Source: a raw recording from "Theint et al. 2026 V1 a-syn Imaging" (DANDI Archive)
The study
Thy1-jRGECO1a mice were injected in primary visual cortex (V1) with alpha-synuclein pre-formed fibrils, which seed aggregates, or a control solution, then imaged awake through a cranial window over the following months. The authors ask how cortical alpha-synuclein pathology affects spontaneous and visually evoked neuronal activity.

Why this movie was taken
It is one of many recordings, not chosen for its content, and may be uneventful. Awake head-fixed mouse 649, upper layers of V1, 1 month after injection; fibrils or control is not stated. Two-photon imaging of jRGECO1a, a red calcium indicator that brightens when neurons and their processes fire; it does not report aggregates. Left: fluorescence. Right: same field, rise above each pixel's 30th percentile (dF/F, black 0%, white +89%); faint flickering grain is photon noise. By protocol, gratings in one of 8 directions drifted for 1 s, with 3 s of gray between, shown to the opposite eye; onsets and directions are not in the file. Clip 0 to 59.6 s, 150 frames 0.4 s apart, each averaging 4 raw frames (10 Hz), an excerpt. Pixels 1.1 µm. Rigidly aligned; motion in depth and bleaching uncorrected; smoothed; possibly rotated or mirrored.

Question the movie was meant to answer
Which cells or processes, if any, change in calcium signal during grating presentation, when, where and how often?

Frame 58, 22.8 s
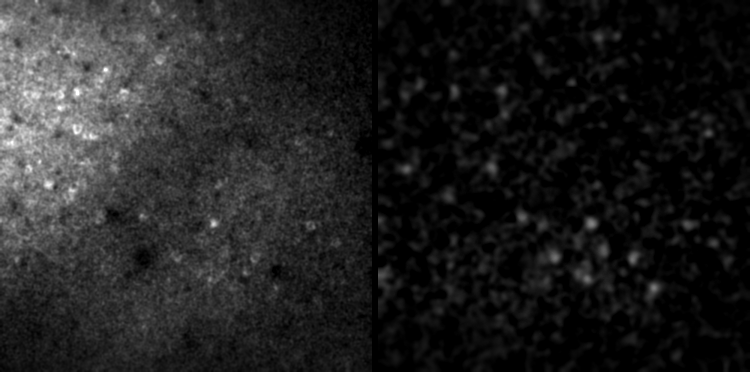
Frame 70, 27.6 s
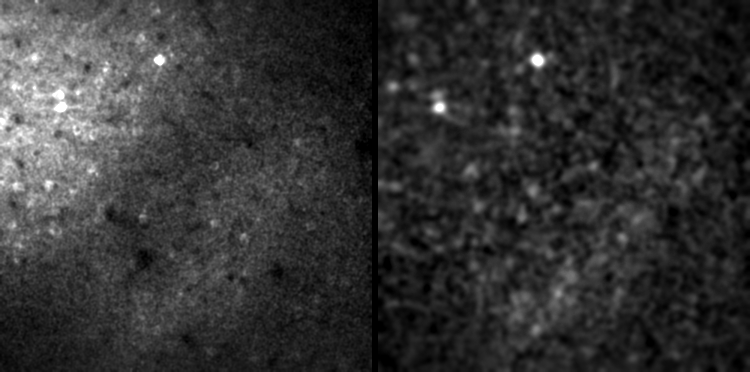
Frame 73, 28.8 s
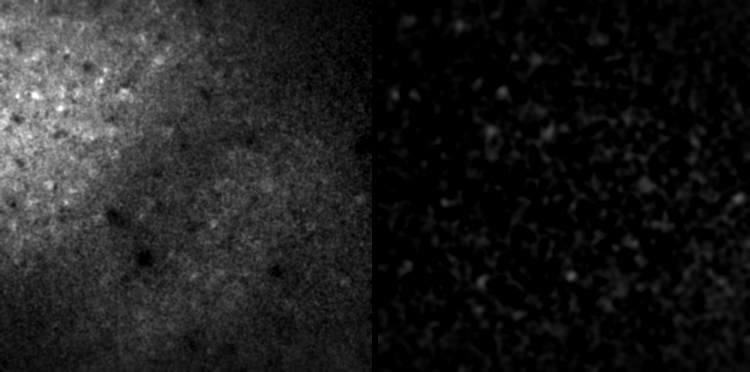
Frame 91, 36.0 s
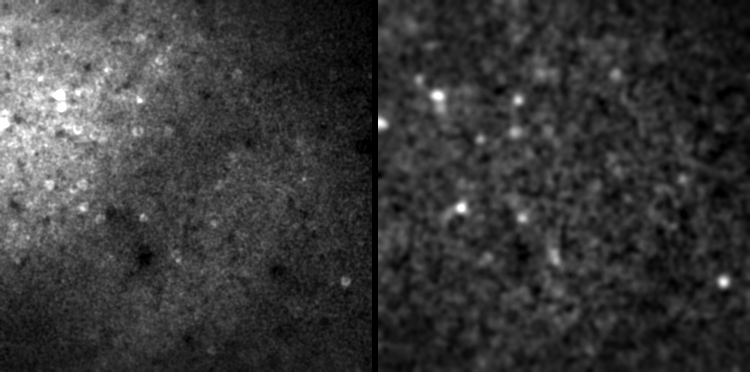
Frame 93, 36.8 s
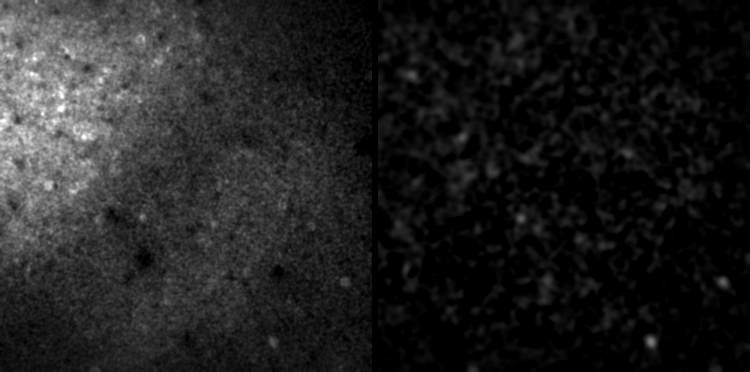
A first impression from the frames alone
The same three distant sites rise together more than once, in the gray part of the inferred cycle. In the sheets the mid-dimmer soma, the body beyond it and the site below the vessel-like gaps are all raised at 20.4, 25.2 and 40.8 s, with unequal strength. The body beyond the soma is only a faint streak at 20.4 s, and the soma is weak at 25.2 s. The body rises again at 44.0 s. If gratings began near 1.7 s and every 4 s after, these times fall about 2.3 to 3.5 s after onset, when gray is expected. The notes treat such events as changing small groups. A fixed set that reassembles would be a recurring ensemble, either driven by grating offset or spontaneous. The field lifts at 25.2 s, so that case is the weakest.

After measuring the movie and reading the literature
Three cells co-activate, with and without grating
Three separated spots in a mouse's visual cortex brighten together somewhat more often than chance (8 times in one minute), but 3 of those 8 come around the inferred time of the moving stripes, so this looks like an ordinary co-active group and not a special gray-screen event.

Three tests this claim needs cannot be run: alignment to the stimulus log (not in the file), the same cells in the dark, and 10 Hz timing. Onset near 1.7 s is inferred.

What is seen. A and C are somata and B a smaller body, all above local neuropil. At the cited times they tend to rise together but unevenly: 0 of 4 cited episodes pass at 2.5 SD. At 1.9 SD, 8 triple runs occur in 59.6 s against about 1.7 expected. That threshold and the sites were chosen after the fact. The fairer test leaves the cited episodes out: 4 runs remain against 1.2 (p=0.02), A-C stays at r=0.53 (p=0.007), B-C (p=0.06) and A-B (p=0.10) are not significant. At 2.5 SD over all frames the triple is marginal, and 6.9% of separated triples do as well.

What must change. The joint rises are not confined to gray: 3 of 8 runs fall 0.3-1.5 s after inferred onset, including both strict ones, at 34.8 and 38.4 s. The pairs correlate more in the stimulus part than in gray with the inferred onset; moving the window 0.4 s earlier reverses this for A-C. In the first reader's favour, A-C and B-C still exceed all 14 shifts within gray, 5 of 8 runs are mainly late, and B is locked to late gray (p=0.012, one of three sites). A and C are not locked.

The 4 s rhythm is supported: 0.25 Hz is the strongest population frequency here, and in this movie 37 of 80 sites are locked, against 4 of 80 in the dark. Two of the other three grating movies do not have 0.25 Hz as their top frequency.

Could processing make it? Averaging four frames makes events up to 0.4 s apart look simultaneous, so order is unresolved, but it cannot link somata 155 µm apart. Alignment is in-plane; depth was checked only by sharpness. The main risk is the excerpt: one minute of a 150 s recording, and r falls to about 0 without some seven events.

Most likely this is a loosely co-active V1 group with shared input; shared tuning and mechanism are untested. Separated co-active triangles exceed shifts in 4 of 4 other movies, but after common-mean regression in 2 of 4, so some of the excess is shared state. Recurring V1 ensembles are known (PMC8376248), as is delayed V1 reactivation (PMC4537103). The source paper could not be opened, and treatment is unknown, so nothing here bears on pathology.

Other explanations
1) Chance plus choosing the sites at co-active frames: about 20%. For: at 2.5 SD p=0.08 and 6.9% of separated triples do as well; held-out AB and BC not significant. Against: held-out AC p=0.007, held-out triples p=0.02. 2) A gray-only ensemble driven by grating offset: about 5%. For: 5 of 8 runs are mainly late; AC and BC exceed shifts within gray; B is locked to about 2.7 s after inferred onset (p=0.012, uncorrected for three sites). Against: 3 of 8 runs in inferred stimulus time, including both that pass 2.5 SD; A (p=0.09) and C (p=0.43) not locked (a first-harmonic test, insensitive to cells with two peaks per cycle). 3) Spontaneous or arousal-linked ensemble: about 10%; not separable without behaviour or log. For: such groups occur in the dark movie, and common-mean regression removes much of the triangle excess in three of the five movies. Against: partial correlations given the population mean stay at AC 0.46, BC 0.37, AB 0.21. 4) Motion, depth, whole-field lift or scan-line noise: about 5%; depth was tested only through a sharpness proxy.

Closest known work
Nearest: PMC8376248 (passages opened): groups of layer 2/3 V1 neurons repeatedly co-active in awake mice, with gratings and spontaneously, detected with circular-shift surrogates; same kind of phenomenon and test. Differs: GCaMP6, one direction per mouse, many sessions, whole populations. Left as new here: only another instance, in three sites and one minute of jRGECO1a. PMC4537103 (opened): grating flashes give an early and a delayed V1 response lasting about 2 s with similar tuning; resembles activity at onset and late in gray, but with brief flashes and no fixed triple. PMC8643497 (opened): alpha-synuclein fibrils raise pairwise correlations in somatosensory cortex during whisking, not at rest; differs in area and stimulus, and treatment is unknown here. PMC11015011 (abstract only): not opened.

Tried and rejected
Scan-line coupling of A and B, which share a row: rejected. Motion, global level: rejected. Direction order repeating every 32 s: not found (lag-8 similarity -0.05 and -0.13). Whole population reassembling at cited episodes: 2 of 6 pairs of the four episodes exceed the random 95th percentile of 0.22 (0.36, 0.30). My earlier triangle counts allowed neighbouring sites that may share light; replaced by separated sites. True 10 Hz timing: not possible.

